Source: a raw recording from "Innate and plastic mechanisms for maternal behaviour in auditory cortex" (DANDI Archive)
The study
Isolated mouse pups emit ultrasonic distress calls, and virgin females can come to retrieve pups while co-housed with a mother and litter. The authors imaged calcium in excitatory or inhibitory neurons of female auditory cortex during pure tones, pup calls, and calls morphed to be faster or slower.

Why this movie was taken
It is one of many raw recordings, not chosen for what it shows, and may be uneventful. NV108 (C57BL/6) is a pup-naive virgin never co-housed, a control for hearing calls under the microscope on three consecutive days; this is day 2. Morphed calls (changed interval between syllables) were played; the file name includes j5b, listed as a prototype call. Sound times are not stored. One grey panel: in vivo two-photon imaging of a calcium indicator (type not recorded) in excitatory neurons; cells brighten as calcium rises with firing. The clip is raw frames 1132-1365 of 2020, at about 3.9 frames/s, 0 to 58.62 s. A centred 5-frame running mean (1.3 s) and slight smoothing blur fast changes; contrast is fixed. Motion and bleaching are uncorrected; fine flicker is photon noise. Scale not recorded; the view may be rotated or mirrored.

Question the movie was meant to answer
Does activity of excitatory cortical neurons in a naive female change while morphed calls are played, and does repeated exposure under the microscope alone alter this?

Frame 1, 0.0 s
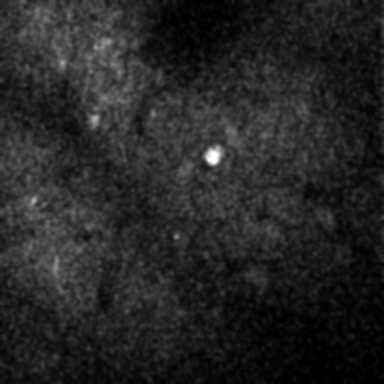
Excitatory neurons of the auditory cortex in a pup-naive female are near rest at this first moment, with most cell bodies barely brighter than the neuropil, the mesh of dendrites and axons around them. In these neurons, sound-driven input from thalamus and other cortical cells triggers spikes. Calcium then enters through voltage-gated channels and binds the indicator, so a cell brightens within a fraction of a second and fades more slowly as calcium is pumped out. Local inhibition usually keeps firing sparse, so in other auditory cortex recordings only a few cells answer any one sound. The experiment asks whether calls with altered syllable timing drive these cells, and whether hearing them on repeated days is enough to change that.

Faint rounded patches near the centre are probably somata with low calcium, and small spots and a thin streak at the left are probably pieces of dendrite or axon. The dark band and dark upper region probably lie under blood vessels, which absorb light. One compact body far outshines everything else. It could be a neuron caught firing, or one holding steadily high calcium or indicator, as overfilled or unhealthy cells do; only its changes over time can separate these.

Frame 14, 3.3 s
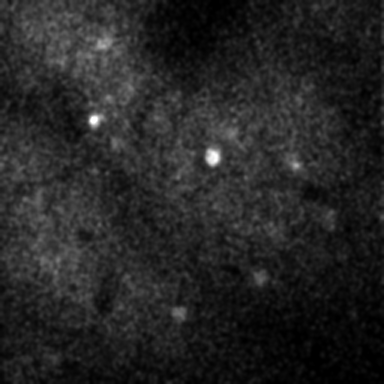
A few excitatory neurons become active one after another while most of their neighbours stay quiet, the sparse firing expected when inhibition limits the local circuit. A faint soma in the lower part of the field brightens by about 1 s and stays raised, and another below it follows from about 2.3 s. The strongest rise comes in a compact body beside the dark band, which is dim until 2.3 s and bright by 2.8 s, probably as a burst of spikes opens calcium channels. A smaller spot to the right appears only at 3.3 s. These onsets are too spread out for one shared volley, and without sound times they could be call-driven or spontaneous.

A tiny spot at upper left brightens and fades within about 3 s, probably a brief calcium rise in a dendrite or bouton, though slight focus drift could mimic this. The brightest body hardly changes, which favours steadily high calcium or indicator, unless saturation hides its changes.

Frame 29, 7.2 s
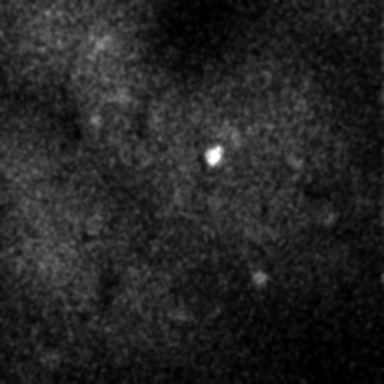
The neuron beside the dark band recovers from its burst. It is still bright at 4.1 s, clearly dimmer by 4.6 to 5.1 s and close to its starting level by 7.2 s. This decay is much slower than its rise and fits firing that has stopped or slowed while pumps clear calcium and the indicator releases it. The smaller spot to the right peaks later, at about 4.1 to 4.6 s, and then fades too, while the lowest soma holds its signal until about 5.9 s before declining.

The soma above that one sinks by 5.9 s but brightens again by 6.7 s, probably from renewed spiking, as its neighbours fall. These staggered time courses point to separate inputs more than one shared drive, though calls could still contribute.

The brightest body gains a small lobe on one side by about 4.6 s and keeps it. An adjoining process or second cell may have become active, or focus may have shifted slightly, so its steady-calcium reading is less secure.

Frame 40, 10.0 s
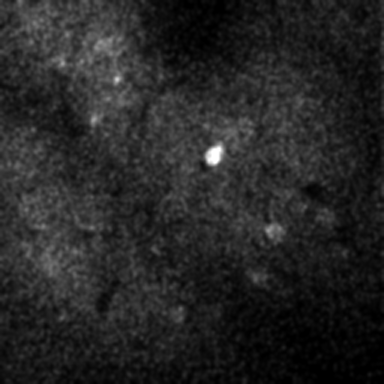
Activity passes from one excitatory neuron to a near neighbour while most of the local population stays quiet. The lower soma that re-brightened near 6.7 s is still raised at 7.7 s, then fades gradually to a dim patch by 10.0 s, as expected when spiking slows and calcium is cleared. Just above it, a soma barely distinguishable from neuropil at 7.2 s emerges at about 8.7 s and brightens steadily to 10.0 s, probably from a new burst or continued spiking; the time-averaging hides which. Their opposite trends suggest different input or inhibition, but not that one drives the other.

The lowest soma returns faintly by 9.5 to 10.0 s. A tiny upper-left spot also appears then, perhaps a dendrite or bouton, while thin processes at the left become clearer, so a slight focus shift may contribute.

The lobe on the brightest body weakens around 8.2 to 9.0 s and returns, so it was not kept steadily as I said; fluctuating calcium or small movements could explain this.

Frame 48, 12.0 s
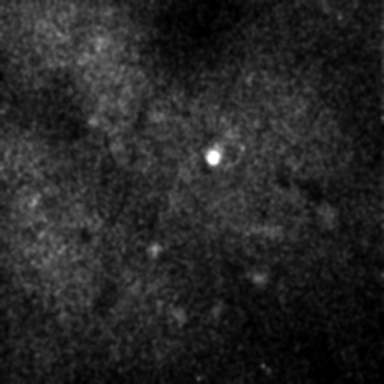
Activity passes between excitatory neurons again: one soma winds down while two others in the lower field become active. The soma that rose until about 10 s falls most of the way back by 12.0 s and looks like a faint streak from 11.0 s. Calcium clearance after spiking probably explains the fall; its changed outline may be a process or soma edge left visible, or a slight local movement. A small body in the lower part of the field brightens from about 10 to 12 s, and the lowest soma, active earlier near 4 s, rises again to a peak near 11 s. These different time courses point to separate inputs more than one shared drive.

The upper-left spots and thin processes at the left fade, while a faint ring emerges beside the brightest body, probably a quiet neuron cut through its middle, with indicator in the cytoplasm but little in the nucleus. A depth shift could do this. However, the small dark gaps, probably capillaries in cross-section, are already present at 10.0 s and do not deepen as a group, and the fine texture of the neuropil is unchanged, so a slide of the whole plane is unlikely.

The brightest body loses its lobe but stays intense, favouring a separate structure for the lobe and steadily high calcium or indicator in the body.

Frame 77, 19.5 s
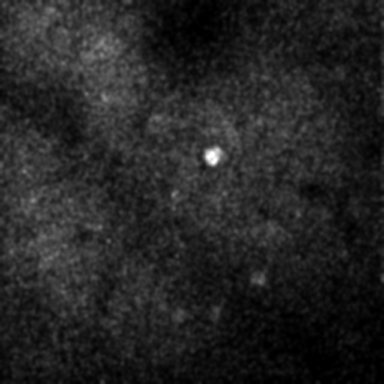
Two excitatory structures show brief activity while most of the population stays quiet. The lowest soma, which also brightened near 4 and 11 s, is barely visible at 13.3 s, clearly brighter at 14.6 s, then fades through 16.9 s to a dim patch by 19.5 s. This quick rise and slower fall fits a short burst followed by calcium clearance, and its return at the same place marks one neuron firing repeatedly. The soma to its right stays nearly steady throughout, which argues against a focus shift as the whole cause.

Beside the dark band, but more than a soma's width from the body that fired near 2.8 s, a small structure with a short process brightens by 13.3 s, dims at 14.6 s, returns at 15.9 s and then fades. It may be a soma edge or dendrite with two calcium rises, but small movements could produce the same flicker, especially as the ring beside the brightest body also fades by 13.3 s.

The lower body that brightened before 12.0 s sinks into the neuropil by about 17 s, through calcium clearance or loss of focus. The brightest body regains its lobe around 15.9 to 16.9 s and stays intense. None of this shows a population-wide response.

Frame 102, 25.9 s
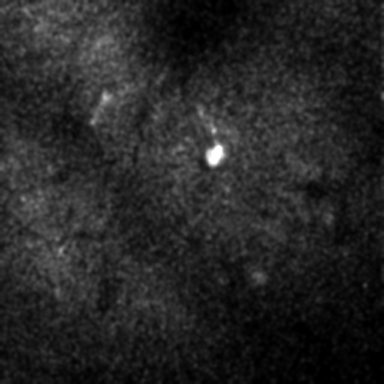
Several excitatory neurons become active within about a second or two of each other, the closest thing so far to a shared drive, though still only a handful of cells. Beside the dark band, the structure with a short process that flickered near 13.3 and 15.9 s now shows as a compact body with tapering processes, bright by 20.5 s and fading through 23.8 s to a trace at 24.8 s. The separate body that fired near 2.8 s stays dim. A small soma to its right peaks near 21.2 s and the lowest soma near 22.0 s, while the steadier lower soma strengthens until about 22.5 s. Fast onset with slower, cell-specific decay fits spiking followed by calcium clearance. A call or a spontaneous network event could recruit them together.

By 25.9 s the dark-band body brightens again, now with a streak running from it, while a thin process above the brightest body and fine processes at the left also emerge. Calcium entering dendrites as their cells fire could explain this. A slight depth shift could too, although the neuropil texture does not visibly change. The process joins the brightest body at its lobe, so the lobe may be a dendrite's base rather than the separate structure I favoured.

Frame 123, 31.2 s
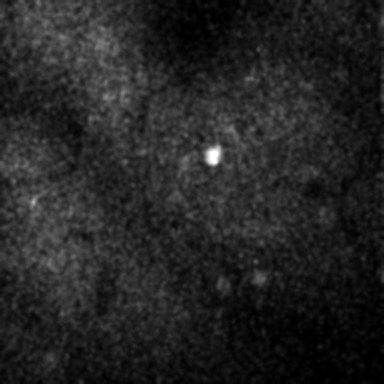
Two excitatory neurons well apart become active about a second from each other, while most of the population stays quiet. Beside the steadier lower soma, a neighbour that had stayed near the neuropil level until now is absent at 25.9 s, faint at 26.6 s and clear by 27.6 s, then slowly dims but stays visible to 31.2 s. The lowest soma, active at 14.6 and 22 s, stays dim, so this is a different cell. A soma on the far side of the lower field emerges by 27.6 to 28.7 s and is fading by 31.2 s. Spiking followed by slow calcium clearance fits both, and the steady partner argues against focus alone. A call or shared cortical input could recruit them, but two cells are too few to tell this from coincidence.

Beside the dark band, the body peaks near 26.3 s and fades with its streak over the next few seconds, as calcium clearance would produce. The process above the brightest body disappears by 27.6 s and the lobe shrinks more slowly. A small drift in depth could contribute to these losses, but nothing in the surrounding neuropil requires it. A small patch beside the brightest body brightens at 29.4 to 30.2 s and fades by 31.2 s, through activity or such a drift.

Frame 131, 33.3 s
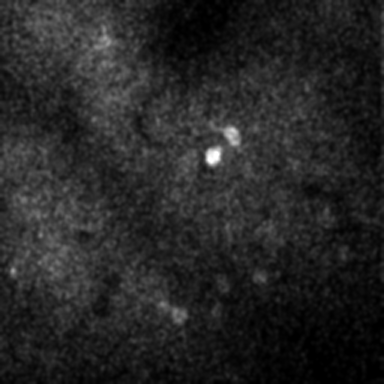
Two excitatory neurons well apart become active within about a second, again recruiting only a handful of cells. Next to the brightest body, a soma that was a faint patch at 31.2 s starts to rise by about 32.0 s and is bright by 33.0 s. Its rim outshines its centre, as expected when the indicator fills the cytoplasm but is sparse in the nucleus, and a short process, probably a dendrite, leaves it. The intense neighbour stays nearly constant, so a burst of spikes letting calcium in is likely.

In the lower field, the lowest soma, the one active near 14.6 and 22 s, fires again: hardly visible at 32.5 s, it is clear by 33.0 s with a smaller spot beside it. Its repeated rises at one place, at times when the neighbouring cells behave differently, favour spiking. The plane may also have moved slightly, because a left-hand streak fades as a tiny upper-left spot appears, so focus could add to this onset. The soma beside the steadier lower one, active since 27.6 s, keeps fading, consistent with calcium clearance. A call or shared cortical input could link the two risers, but coincidence remains possible.

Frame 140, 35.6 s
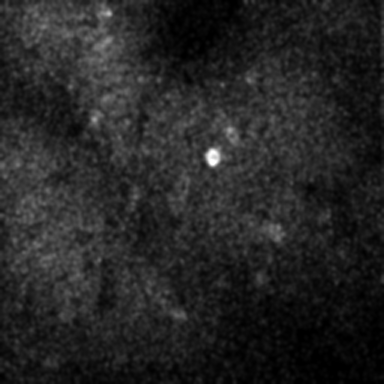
The neuron next to the brightest body winds down after its burst, dimming steadily from 33.3 to 35.6 s and leaving a faint patch. This fall, slower than its rise, fits calcium clearance once spiking slows. The lowest soma, which rose with it, stays bright to about 34.0 s, then shrinks to a weak streak by 35.6 s.

As these fade, the lower right-centre soma, the one that rose between 8.7 and 10 s, becomes clear again by 35.3 to 35.6 s, probably from new firing. The plane may shift slightly at the same time, which would add to the dimming: upper-left spots strengthen by 34.3 s, a left-hand spot is lost by 34.8 s, and a structure beside the dark band and faint outlines below the brightest body emerge by 35.3 s. Local calcium rises could explain some of these, since one upper-left spot rises and falls as a transient would.

The brightest body now shows a slightly dimmer centre, perhaps its nucleus in a new section. If so, its indicator is not evenly filling the nucleus, which weakens the overfilled-cell reading, though noise or saturation could mimic this.

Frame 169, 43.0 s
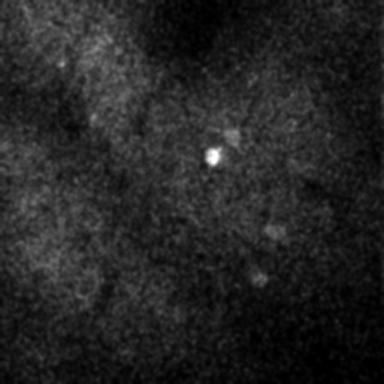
Excitatory neurons fire in turn, then three become brighter together within about a second, as a shared drive would produce. The lower right-centre soma peaks near 36.3 s and fades to almost nothing by 40.4 to 41.7 s, a slow fall that fits calcium clearance after spiking. The neuron beside the brightest body is lost by 38.1 s. The lowest soma brightens again, peaking near 40 s, and the small soma beside the steadier lower one follows at about 40 to 42 s. Between 41.7 and 43.0 s the lower right-centre soma and the brightest body's neighbour both return, and the steadier lower soma, only faint until then, strengthens. A call or a spontaneous cortical event could recruit all three.

A slight depth change may contribute, so this is not secure evidence of shared firing. By 43.0 s a trace of the lobe on the brightest body is back, an upper-left spot appears, and a faint ring, probably a quiet neuron cut through its nucleus, emerges at lower left. The returning neighbour looks more evenly filled than before. The neuropil around them shows no matching change.

The brightest body's dim centre has gone by 38.1 s, so I should not have used it against the overfilled-cell reading.

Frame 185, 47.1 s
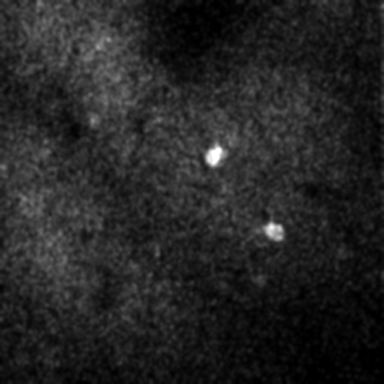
One excitatory neuron, the lower right-centre soma, becomes strongly active twice while the two cells that brightened with it near 43.0 s fall away. It is bright by 43.8 s, dims by 45.1 to 45.8 s, then climbs to its strongest level by 47.1 s. The neighbour beside the brightest body fades almost into the neuropil by 45.1 s, and the soma below also weakens. If a shared drive recruited all three, only this cell kept or regained its firing, perhaps through stronger input or weaker inhibition.

A slight depth change may deepen the dip, because the brightest body loses its lobe at 45.1 to 45.8 s and regains it by 46.3 s, in step with the soma. The surrounding neuropil keeps its pattern, though, and the final rise slightly exceeds the earlier peak without its former partners returning. Both favour renewed spiking and calcium entry. By 46.3 s this soma shows a brighter rim around a dimmer centre, consistent with indicator largely excluded from its nucleus, and a faint process, probably a dendrite, extends from it.

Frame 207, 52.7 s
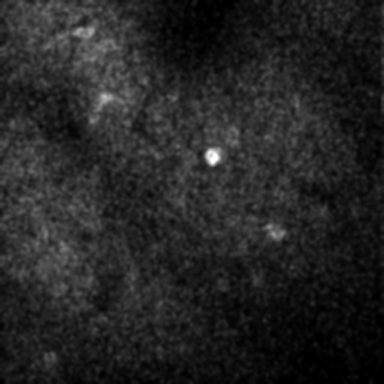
The lower right-centre excitatory neuron stays active in a further burst before winding down, while most of the population stays quiet. It dims to a little over half its peak by 48.9 s, then recovers almost completely, to over nine-tenths of its peak at about 50.3 s, before falling to about half by 52.7 s, when its outline has become irregular. The brightest body's lobe shrinks through the dip and does not return with this recovery, so focus is a poor explanation and a renewed burst of spikes is likely. Calcium clearance probably drives much of the later fall.

Near the end an elongated upper-left structure appears by 51.7 s, and a branched one beside the dark band by 52.7 s, in the place of the body that was bright at 20.5 s and of the streak seen at 25.9 s. It is probably that cell with its dendrite, filled by a new calcium rise, although a slight depth shift could also expose it. The brightest body shows a small dark spot again, but off its centre and no deeper than spots that come and go at other times, so it is more likely noise than a nucleus or a returning depth.

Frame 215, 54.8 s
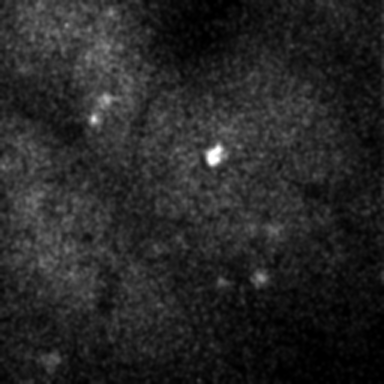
Several excitatory neurons brighten within about two seconds while the lower right-centre neuron keeps fading, a small cluster of activity that a shared drive could produce. Two neighbouring somata in the lower field, the pair seen together near 28 to 31 s, are barely visible at 53.0 s and clear by 53.5 s. The larger stays bright to 54.8 s, while the smaller has begun to weaken. The soma on the far side of the lower field, last clearly bright near 29 s, also rises, to a peak near 54.4 s. Spiking and calcium entry in all three would fit.

Beside the dark band, the branched process fades and breaks up by 54.5 s, and a compact body joined to its lower end appears and strengthens by 54.8 s. This is the body that fired near 2.8 s, distinct from the one that was bright at 20.5 s. The brightest body's lobe returns at the same moment. A depth shift could bring up several structures at once, but the neuropil pattern does not change across these rises, so coordinated calcium entry is at least as likely. Without sound times, a call cannot be told from spontaneous activity.

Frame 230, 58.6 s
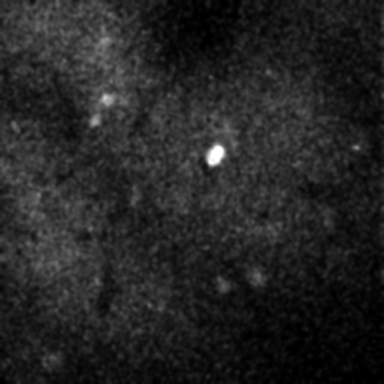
Beside the dark band, calcium peaks first in the compact body and then in the structure joined to it by a faint bridge, while most excitatory neurons stay quiet. The body is strongest at about 55.3 to 56.1 s and dims as its partner peaks near 57.3 to 57.9 s; both are weaker by 58.6 s. A tilted soma and dendrite sliding through the plane could do this. But the body brightened without its partner near 3 s and the partner without the body near 21 s, and the neuropil holds its pattern now, so separate bursts in two adjoining cells, or in two compartments of one, fit better. The bridge is probably a dendrite.

In the lower field, the larger soma fades after about 57.3 s, while the smaller is nearly lost by 56.8 s and returns by 57.9 to 58.6 s, so they do not follow one shared drive. The brightest body and lobe merge into one oval by 57.3 s as the lobe's signal rises to rival the body's, helped by saturation, and stay intense. The clip ends without a clear population-wide response; without sound times, it cannot show whether calls drove any of these cells.

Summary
In auditory cortex, excitatory neurons spike when thalamic and cortical input overcomes local inhibition; calcium then enters, the indicator brightens, and the signal fades as calcium is cleared. Here, activity stayed sparse and staggered, with most cells near the neuropil level throughout. Beside the dark band, a compact body brightened near 3.3 and 55.7 s, and a separate, adjoining one near 13, 16, 21, 26, 53 and 58 s. The lowest soma rose most often, near 4, 11, 15, 22, 34 and 40 s. A handful of cells rose within two or three seconds at 20 to 22.5 s, and another at 53 to 55.5 s. The neuron next to the brightest body rose by 33.0 s. The clearest firing came from the lower right-centre soma, raised near 9.7, 36.3 and 44 s, strongest at 47.1 s, almost as strong at 50.3 s, down to half by 52.7 s and near its resting level by 58.6 s. The neuropil pattern showed no lasting change of depth or position, so most rises are probably calcium, although brief or very small shifts cannot be excluded. One body stayed intense throughout.

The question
This movie answers the question only in small part. Activity of individual neurons probably does change during the recording: the lower right-centre soma is faint at 0.0, 7.2 and 31.2 s, intense at 47.1 s and faint again at 58.6 s. No population-wide response appears, which fits the sparse code found in awake rat auditory cortex, where sounds strongly drive under 5% of neurons at any instant (PMC2214813). Without sound times, I cannot say whether calls, their altered timing or spontaneous firing drove any rise. One part of one session cannot show an effect of repeated exposure. That needs the same cells matched across the three days, motion-corrected and aligned to each call, then compared with co-housed females.

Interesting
1. One body stays intense from 0.0 to 58.6 s while its lobe comes and goes. It may hold high calcium or excess indicator, perhaps in an unhealthy cell, with the lobe a dendrite's base. In another recording from the same day, at a slightly different depth, a body at this place stands out much less, so its brightness may be neither fixed nor a sign of overfilling. Confidence is high that it persists here, low on cause. A depth stack, unsaturated imaging and a calcium-independent marker would test this.

2. The lower right-centre soma rises near 9.7 s and then four times between 36.3 and 50.3 s, the last two after its partners faded. It may receive stronger input or weaker inhibition than its neighbours. Confidence is fairly high for firing, low for cause. Call-aligned trials and targeted electrical recording of spikes and inhibitory input would test this.

3. The lower-field pair is visible together at 31.2 and 58.6 s, but its members often rise and fade separately, and their signals correlate no better than time-shifted ones. There is no sign of shared input here. Confidence is low to moderate, given so few events. Motion-corrected correlations over many calls, with a second structural channel, would settle this.

